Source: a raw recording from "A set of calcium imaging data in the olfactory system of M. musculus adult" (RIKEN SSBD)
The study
In vivo two-photon GCaMP imaging of the adult mouse olfactory system (sensory neurons, their axon terminals, mitral/tufted cells), comparing activity during nasal airflow (natural breathing, artificial sniffing or continuous flow) and during odors at several dilutions.

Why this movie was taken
It is one trial of a guaiacol/acetophenone series with continuous or periodic airflow. File labels suggest acetophenone 1:100 with continuous airflow in place of sniff pulses; the odor itself may be pulsed. The signal is thought to come from mitral/tufted cells, probably dendrites in glomeruli (inferred); GCaMP variant not recorded. Both panels show the same 509 x 24 µm strip, 0.66 µm per pixel. Top: gray fluorescence, brighter with more calcium. Bottom: dF/F against the 47-52 s mean, blurred: black no change, red +30%, yellow +80%, white +150% or more, blue -25%, cyan -50%. Frames are 0.106 s apart, each the mean of 3 scans, covering 47.0-68.8 s of a 76 s recording. Stimulus times are not recorded; onset near 54 s is inferred from sampled trials of the series. No motion or bleaching correction, so shifts can mimic signal changes; detector offset not subtracted.

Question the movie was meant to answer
Does fluorescence along the strip change around the presumed odor time under continuous airflow, and if so where, when and in which direction?

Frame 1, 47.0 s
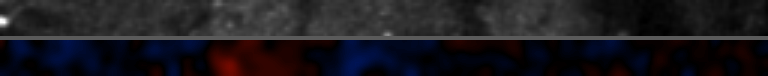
Mitral and tufted cells, the output neurons of the olfactory bulb, are probably resting here before odor arrives, with spontaneous activity that differs from patch to patch. In the mouse bulb, sensory neurons carrying the same odorant receptor converge on one glomerulus, where they excite the apical dendritic tufts of its mitral and tufted cells through glutamate. Periglomerular and short-axon cells limit that drive, within and between glomeruli, so an odor can excite some outputs and suppress others. Calcium entering active dendrites brightens GCaMP, which lags and smooths the firing. Each sniff normally delivers odor in pulses, and airflow alone can drive sensory neurons mechanically; continuous flow removes that rhythm, so the trial probes what acetophenone does to the output without it.

The strip holds finely textured patches roughly 60-130 µm wide with darker gaps, fitting glomerular neuropil, though their identity is inferred. Calcium is modestly above its 47-52 s mean in one patch left of centre, most strongly at its left edge, and slightly below it in the neighbour to its right. Since that average includes this frame and later ones, this is fluctuation within the presumed pre-odor period, probably from ongoing firing or airflow-driven input, and not an odor response.

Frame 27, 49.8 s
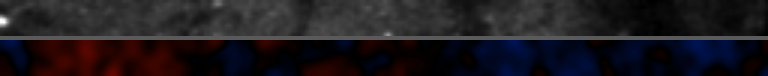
The output neurons appear to stay at rest, with calcium wandering around baseline and no patch settling into a sustained rise or fall. The elevation left of centre at 47.0 s was gone by 47.4 s, when most of the strip dipped slightly together. Small rises then came and went in different patches: the central one near 48.0 s and again at 49.0 s, the right-hand one near 48.6-48.8 s, and now the leftmost one, while the right-hand patch sits slightly low. All are weak, well under the +30% mark.

The two halves of each patch rise and fall almost together, while different patches are only loosely related. Detector noise would not do this; firing or sensory input shared by the tufts of one glomerulus would, and basal activity specific to each glomerulus, driven partly by airflow, is known in the mouse bulb (PMC13116878). The dip across several patches at 47.4 s may be a shared change in drive or a slight movement in depth; sideways the neuropil stays still to within 0.1 µm. Continuous airflow imposes no rhythm of sniff-like size here.

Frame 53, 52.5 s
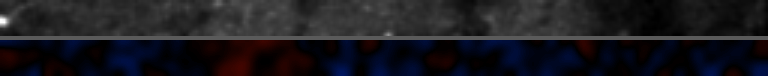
The output neurons are still at rest, and their weak calcium fluctuations remain organised patch by patch. The patch left of centre is weakly up at 50.2 s; the leftmost one, back at baseline by then, rises again to its largest value so far at 50.3-50.5 s. The right-hand patch rose at 51.1 s, was slightly low at 51.6 s and was modestly up again at 52.1 s, while the leftmost patch was low. The patch left of centre and the central one rose together near 51.9 s, and the former is weakly up again now.

These rises fill a patch and stop near its dark borders: the two halves of a patch follow each other closely, while neighbouring patches are nearly independent. That strengthens the reading of each patch as one glomerulus whose tufts share spontaneous or airflow-driven input, since detector noise would not respect those borders. The broad dips at 50.7 and 51.6 s could still reflect shared drive or movement in depth.

The last samples lie outside the baseline window yet stay near zero, so there is no obvious drift and no sign of an odor response before the presumed onset near 54 s.

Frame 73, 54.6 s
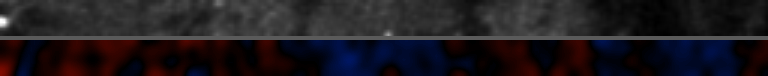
The output neurons show no clear odor response yet, although 0.6 s has passed since the presumed onset. Calcium still flips patch by patch: the leftmost patch is low at 52.8 s, up at 53.2 s, low again at 54.3 s and weakly up now, while the central patch has dipped. The present rise is no larger than the one at 53.2 s, before the presumed onset, so it cannot be assigned to acetophenone.

The patch left of centre is low at 53.2 s while both neighbours are up, then high at 53.6 s while the leftmost is low, and the right-hand patch has its own brief rise at 53.5 s. Such opposite changes, bounded by patch borders in tissue that stays laterally still, argue against movement. Separate airflow-driven or spontaneous input to each glomerulus could produce them, and lateral inhibition is possible but untested. Reversals within about 0.4 s imply a fairly fast indicator, with noise adding to each value. Odor delivery and transduction delays, or a later true onset, could explain the absence of a response.

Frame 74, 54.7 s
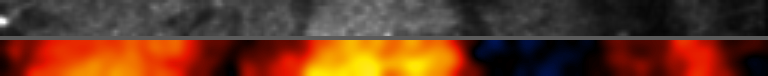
Mitral and tufted cells in several glomeruli have probably just been driven by odor: within one 0.1 s frame step, calcium climbs far beyond any earlier fluctuation. The central patch, slightly below baseline a moment ago, reaches about +80%, the leftmost roughly +50%, and the patch left of centre and a small one at the far right about +30% or less. The right-hand patch stays near or slightly below baseline, too weakly to call suppression.

The near-simultaneous start suggests a shared trigger, most likely acetophenone reaching the epithelium, while the unequal sizes fit receptor-specific input. Broad recruitment would be plausible at a 1:100 dilution, which is strong. The steep rise probably reflects synchronous burst firing, or dendritic calcium entry, across the tufts of each glomerulus. The central response stops sharply at the border with its unresponsive neighbour, and the texture brightens in place, arguing against movement. An abrupt airflow change remains possible without a stimulus record.

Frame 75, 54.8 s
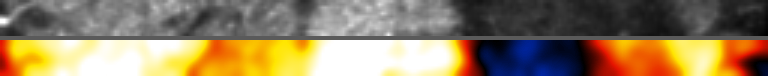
The driven glomeruli are still recruiting, so the output neurons are on the steep rising phase of the response. One frame later, calcium in the central patch has reached the display ceiling of +150% over most of its area, and the leftmost has reached or neared it over about half. The patch left of centre has climbed to roughly +50-80%, including its left part, which was near baseline, and the small far-right patch has gone from about +30% to about +110%. Continued synchronous firing and glutamate-driven dendritic calcium entry, integrated by GCaMP, would produce this climb.

The right-hand patch moves the other way, and its dip is now continuous, at about -10%. That favours real suppression of tonic firing, either by periglomerular or short-axon cells recruited by active neighbours, or through reduced sensory input. The second is a serious rival: in other imaging of these cells, suppressed calcium nearly always came with suppressed glutamate input (PMC8059884). Light spilling from the bright neighbours would raise its signal, not lower it. The neuropil texture has not moved between these frames, so lateral displacement does not explain the fall.

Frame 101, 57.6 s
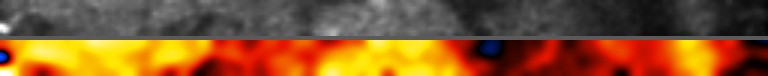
The odor response has become a regular train: the driven glomeruli fire together in five bursts, about 0.6 s apart. Calcium in the leftmost and central patches reaches or nears the +150% ceiling at about 54.9, 55.5, 56.2, 56.8 and 57.4 s and falls to about +40-75% between. At 55.3 s, for example, the central patch is near +55% and the leftmost near +75%, and at 56.6 s the central one is already climbing into the next burst ahead of the leftmost. Pulsed odor is the likeliest pacemaker, since no such rhythm ran before the odor as breathing or airflow would predict; mitral and tufted cells are known to follow odor pulses (PMC9145232). The patch left of centre adapts quickly, its peaks falling by nearly half after the first burst, while the central one's hardly shrink.

The right-hand patch dips at every burst, by roughly 10-15%, and returns to baseline or weakly above it between. The dip is deepest at the first burst and its rebounds grow, reaching about +15-20% at 57.1 s. Phasic lateral inhibition or a rhythmic loss of sensory input, with rebound or excitation of its own, would fit. Meanwhile the tissue slides steadily sideways by about 4 µm. That slide is not rhythmic and cannot make the bursts or dips, but it leaves paired false loss and gain, as at the bright spot on the left edge.

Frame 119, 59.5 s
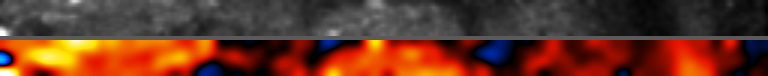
The output neurons remain locked into a rhythm, with two groups of glomeruli active in opposite phases. The leftmost and central patches reach the +150% ceiling at 57.9-58.0, 58.5-58.6 and 59.2 s and relax between, and the far-right patch follows more weakly. The cycle is 0.60 s, sampled well enough to exclude a faster rhythm. Within each burst the central patch leads the leftmost by about 0.04 s and the patch left of centre by about 0.07 s, fitting one shared pulse that reaches glomeruli with different delays. Pulsed odor remains the likeliest pacemaker.

At each of those peaks the right-hand patch falls to roughly -5 to -10%, and at each trough it returns to about +10-15%. Its turn follows the central patch's by only about 0.02 s, less than one frame. Such regularity fits cyclic lateral inhibition or loss of sensory input, with rebound or delayed excitation. Its dips are now shallower than at the start, so excitation may be building underneath or the suppression weakening.

The driven patches' troughs hold near +35-55%, so calcium does not fully clear between bursts. The tissue has now slid about 6.5 µm, so the fine fixed losses and gains that have appeared inside patches are displacement; the burst rhythm is absent from that slide.

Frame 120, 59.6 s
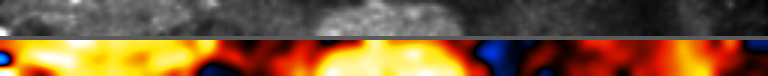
The driven glomeruli have just begun another synchronous burst, catching the output neurons on its rising phase. Within about 0.1 s, calcium in the leftmost and central patches climbs from roughly +35-50% to about +90-100%. The far-right patch rises more weakly, from about +35% to +60%. This burst probably reflects renewed glutamate drive arriving at all three at once. It comes about 0.4 s after the last peak, on time for the next in the 0.6 s cycle, near 59.8 s.

The right-hand patch has only begun to follow in the opposite direction, easing from about +10% to near baseline. Its left part already lies below baseline, though there the displaced tissue adds a fixed loss, while some of the rest is still weakly up. At 54.8 s its dip likewise deepened after its neighbours began rising. Lateral inhibition could give this order, since GCaMP falls only as calcium clears after firing stops, but the fall here is still small.

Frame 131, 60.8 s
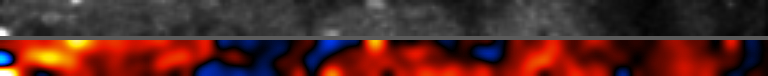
The odor-driven glomeruli fire two more discrete bursts, then relax further than at any time since the response began. Calcium in the leftmost and central patches reaches the +150% ceiling in places at about 59.7-59.8 and 60.3 s, lies near +40-50% between these peaks, and is now down to roughly +15-30%. These bursts keep the steady 0.6 s cycle, so the rhythm did not slow or falter as it ended. Most of each decline takes about 0.2 s, which demands a fast GCaMP; movement is not needed, since the tissue lies still over these frames and a repeat trial with almost no displacement shows declines just as fast.

The right-hand patch falls to about -5 to -10% at both peaks and rebounds within about 0.3 s. It is now at roughly +20-30%, higher than at any time in these two cycles, while its neighbours are lowest. This fits phasic suppression over a weak excitation of its own. A small spot at its left stays low in every phase, which now looks like displacement, since the tissue sits about 6.7 µm from where it started.

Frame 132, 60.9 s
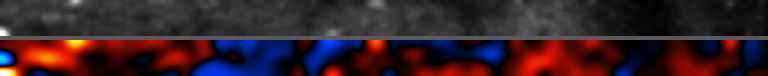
The driven output neurons have missed a beat: calcium is still clearing at 60.9 s, when the next burst of the 0.6 s cycle should be near its peak. The leftmost patch slips to roughly +10-30% and the central patch to near baseline over much of its area. The drive has probably stopped, most simply because the odor pulses ended, though one missing burst could also be a longer gap.

The patch left of centre, excited throughout the response, now lies more broadly below baseline, at about -10%. Its tufts may be inhibited after their excitation, or firing less than at rest.

The right-hand patch stays weakly up, with its core near +20% and small areas near +30%, and if anything eases slightly, so its rebound has levelled off rather than growing as its neighbours fall. The tissue does not move sideways in this step, and the patches change by very different amounts, so movement explains little of the decline. The persistent paired gain and loss at the left edge shows that the tissue remains displaced.

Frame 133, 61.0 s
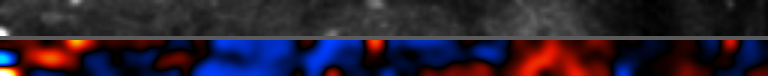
The driven glomeruli have finished clearing the last burst and are now sinking to or below their pre-odor level, with no new burst about 0.7 s after the last peak. The central patch, near baseline a frame ago, is slightly below it over most of its area. The leftmost has lost its rise except toward its left end, where displaced tissue adds a false gain, and the patch left of centre is more uniformly low, at about -15%. Odor drive has probably lapsed. An undershoot could come from inhibition outlasting the excitation, from spike afterhyperpolarization pausing tonic firing, or from reduced sensory input.

The right-hand patch keeps a core near +20-30%. With its neighbours quiet, rebound or weak excitation of its own still fits. That core argues against an equal loss of light everywhere, and the tissue is laterally still across these frames. A repeat trial with almost no displacement also sinks below baseline after its bursts, so the undershoot is probably real, although one trough cannot show whether the response has ended.

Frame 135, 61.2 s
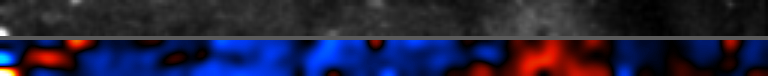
The excited output neurons are settling into a shared undershoot, with no new burst about 0.9 s after the last peak. Calcium in the central patch keeps falling, from just under baseline to about -15% over most of its area, and the leftmost patch is now mostly slightly low except at its left end. The patch left of centre hardly changes, at about -15 to -20%, so it may already be close to its floor. Falling below the pre-odor level implies that tonic firing has dropped and not merely that the burst has ended; outlasting inhibition, afterhyperpolarization or loss of airflow-driven input could each do this.

The right-hand patch holds its core at about +20%, with small areas near +30%, through both steps while the central patch dims. With the tissue laterally still, that weakens the idea of a strip-wide movement in depth. A plateau outlasting the brief peaks between bursts looks like release from inhibition, or weak excitation of its own.

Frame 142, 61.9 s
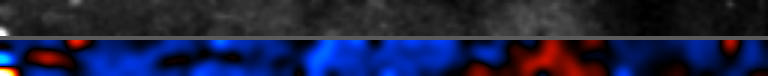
The output neurons stay in the post-burst undershoot, with no new burst about 1.6 s after the last peak. At least two beats of the 0.6 s cycle have now been missed, so the train of bursts has most likely ended, probably because odor drive has stopped or fallen below threshold.

The glomeruli now separate in their recovery. The central patch holds near -20%, so its tonic firing probably remains reduced, and the leftmost deepens slightly to about -10%. The patch left of centre starts back toward baseline, easing from about -15% to about -10% by 61.8 s and staying there. Inhibition or afterhyperpolarization fading at different rates could explain this.

The right-hand patch stays weakly up, its core fluctuating between about +10 and +20% without a clear trend, which fits slow rebound or weak excitation of its own. The fixed gain and loss at the left edge shows that displacement persists, so the steady fine offsets inside patches are not calcium.

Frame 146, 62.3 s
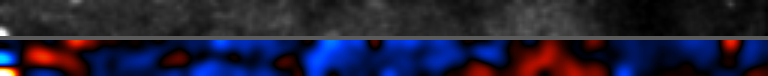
The output neurons remain in the post-burst undershoot, with no new burst about 2 s after the last peak, which strengthens the view that the train has ended. The leftmost glomerulus is now probably beginning to recover. Its calcium eases from roughly -10% to about -5%, mostly in the last two frames, and the weak rise at its left end spreads and reaches about +30% in places. Returning tonic firing as inhibition or afterhyperpolarization fades would explain this; the recovery persists when the tissue's slide is allowed for, although the rise at that end sits on a displacement offset.

The central glomerulus, strongly driven during the train, still lies near -15%, only just starting to ease. Its lag behind the leftmost, and both behind the patch left of centre, suggests recovery set separately in each glomerulus, and argues against one strip-wide shift in depth.

The right-hand patch's core touches about +20% at 62.0 s and then sits near +10-15%, within its recent fluctuation.

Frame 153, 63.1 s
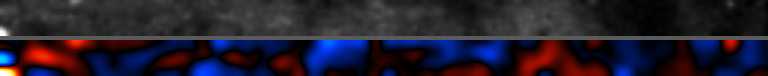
The central and leftmost glomeruli are now leaving the undershoot together, about 2.8 s after the last burst. Over the middle of the central patch, calcium climbs from about -10% toward baseline in small, mostly same-direction steps from 62.4 s, ending slightly above zero in places, and the leftmost climbs from slightly below baseline to about zero. Tonic firing is probably returning as inhibition or afterhyperpolarization fades; the gradual rise does not look like a new odor burst.

The central patch's left part still reads about -15%. Once the roughly 7 µm slide of the tissue is allowed for, that part recovers with the rest, so it carries a fixed loss from displacement and not a separately depressed set of tufts. The patch left of centre, which recovered first, is also near baseline.

The right-hand patch's core stays weakly up, near +10%, favouring a slowly fading excitation or release from inhibition over a brief rebound.

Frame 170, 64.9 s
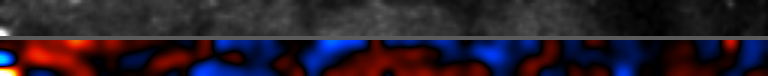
The output neurons are drifting back toward resting calcium, with no further burst in any frame about 4.6 s after the last. The central glomerulus completes its recovery unevenly: its middle and lower part sinks toward baseline at 63.4-63.5 and 63.9 s, but is weakly above it by 64.8-64.9 s. Tonic firing has probably returned there, as inhibition or afterhyperpolarization fades. The leftmost glomerulus also ends slightly up, and its weak gain spreads across most of its left half, reaching about +30% in places. This could be renewed spontaneous or airflow-driven input, but the displaced tissue contributes to it.

The right-hand patch's weak elevation fades to baseline by about 64.1 s and stays there. It therefore outlasted the burst train by some 3-4 s, a slow decay that fits fading excitation, or inhibition returning after release, better than a brief rebound.

The central patch's left part and several small spots stay fixed at loss or gain while the tissue around them changes. Such fine offsets, unlike the earlier patch-filling responses, come from the tissue's displacement and not from lasting suppression.

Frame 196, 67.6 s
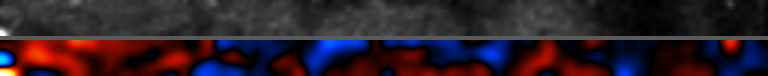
The output neurons have settled into resting-like fluctuation about 7 s after the last burst, and no frame shows the odor-driven glomeruli firing together again.

The central glomerulus lies slightly lower near 65.2-65.4 s, is weakly above baseline by 66.9-67.2 s, then eases. The right-hand patch has two brief rises, at 67.0 and 67.6 s, each lasting about two frames and reaching about +20% only in parts of its core, and sits near baseline otherwise. The central and right-hand patches no longer oppose each other: their fluctuations are almost unrelated, as expected for independent spontaneous or airflow-driven input once the shared odor drive has gone. That ties the earlier opposition to the bursts themselves.

The leftmost glomerulus keeps its weak gain, near +30% in places. Because its fine pattern of gain and loss stays almost fixed, like that elsewhere, residual displacement explains much of it better than sustained firing.

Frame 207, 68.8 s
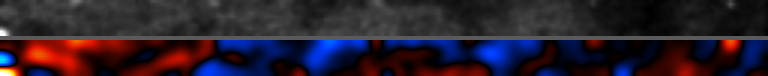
The output neurons end the movie in resting-like fluctuation, about 8.5 s after the last burst, with none of the driven glomeruli firing together again. The right-hand patch loses its brief rise by 67.8 s, is weakly up at 68.3-68.4 s and is slightly below baseline at the end.

The patch left of centre also rises briefly at 68.3-68.4 s, together with the right-hand patch. Such small, passing rises are about as large as the pre-odor activity, from spontaneous or airflow-driven input or noise. The fixed fine gains and losses elsewhere fit the tissue's displacement of about 7 µm, which has not reversed.

Overall, odor probably drove ten bursts, 0.60 s apart, from 54.7 to about 60.3 s in several glomeruli, with opposing dips in the right-hand patch, then an undershoot lasting about 2 s while that patch stayed weakly up. The rhythm began and ended with the response and was absent before and after it, so pulsed odor is the likeliest pacemaker; without a stimulus record this remains an inference. Whether the opposing dips are lateral inhibition or reduced sensory input is also unresolved.

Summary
In the olfactory bulb, receptor neurons excite mitral and tufted cell dendrites within glomeruli, while local interneurons restrain that output. From 47 to 54.6 s, calcium in these presumed output tufts fluctuated weakly, in step within each patch and nearly independently between patches, as expected of separate glomeruli. At 54.7-54.8 s the leftmost and central patches rose toward the +150% display ceiling, with weaker rises left of centre and at the far right, as expected if odor drove several glomeruli together.

Ten bursts followed one another every 0.60 s until about 60.3 s. The right-hand patch dipped at every burst, by about 10-15% at first and 5-10% later, and rose weakly between them. By 61.2-62 s the driven patches lay about 10-20% below baseline; they recovered by about 63 s, while the right-hand patch held a weak rise that faded by about 64 s. No further burst came by 68.8 s. During the bursts the tissue slid steadily by about 7 µm and stayed there, which explains the fixed fine gains and losses that remain.

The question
Yes, fluorescence changes soon after the presumed odor time. It increases from 54.7 s in the leftmost, central, left-of-centre and far-right patches, far beyond the pre-odor fluctuation, and repeats at about 54.9, 55.5, 56.2, 56.8, 57.4, 58.0, 58.6, 59.2, 59.8 and 60.3 s. It decreases in the right-hand patch at those same times. After the bursts it decreases in the driven patches, most at about 61.2-62 s. A repeat acetophenone trial, in which the tissue moved by only about 0.3 µm, shows the same bursts, dips and undershoot, so movement did not make them.

Location, timing and direction are therefore clear. The cause is less so: no stimulus record or odor-free trial is available, and a guaiacol trial under continuous airflow gives nearly the same pattern along the strip, so the response cannot be called specific to acetophenone or fully separated from an airflow change. True dF/F peak sizes are hidden by the display ceiling.

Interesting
1. The glomeruli burst every 0.60 s although airflow was supposedly continuous. Before odor this trial lacks that rhythm, while a periodic-airflow trial shows it plainly with swings of about 20%. That argues against residual breathing or airflow and for odor pulsed at the sniff rate; output neurons are known to follow odor pulses (PMC9145232). I am confident of the rhythm, moderately so of the pacemaker. Recording odor concentration and respiration, and holding the odor steady, would settle it.

2. The right-hand patch falls as its neighbours peak, within about 0.02-0.04 s of them, and rises between. The opposition is secure, since repeat trials share it. Its cause is open. Short-axon cells release GABA and connect glomeruli (PMC7304284), but strong lateral inhibition of a given output neuron is scarce (PMC6367436), and suppressed calcium in these cells nearly always comes with suppressed glutamate input (PMC8059884). Imaging glutamate and calcium together in this glomerulus, then blocking GABA-A receptors locally, would separate the two.

3. After the train, driven patches sink below baseline and recover in order: left of centre first (about 62.0 s), then the leftmost and central within about half a second of each other. The undershoot is probably real, because it recurs without displacement, but I have low confidence in its mechanism: outlasting inhibition, afterhyperpolarization or reduced sensory input. Imaging sensory terminals in parallel would show whether input or output is depressed.

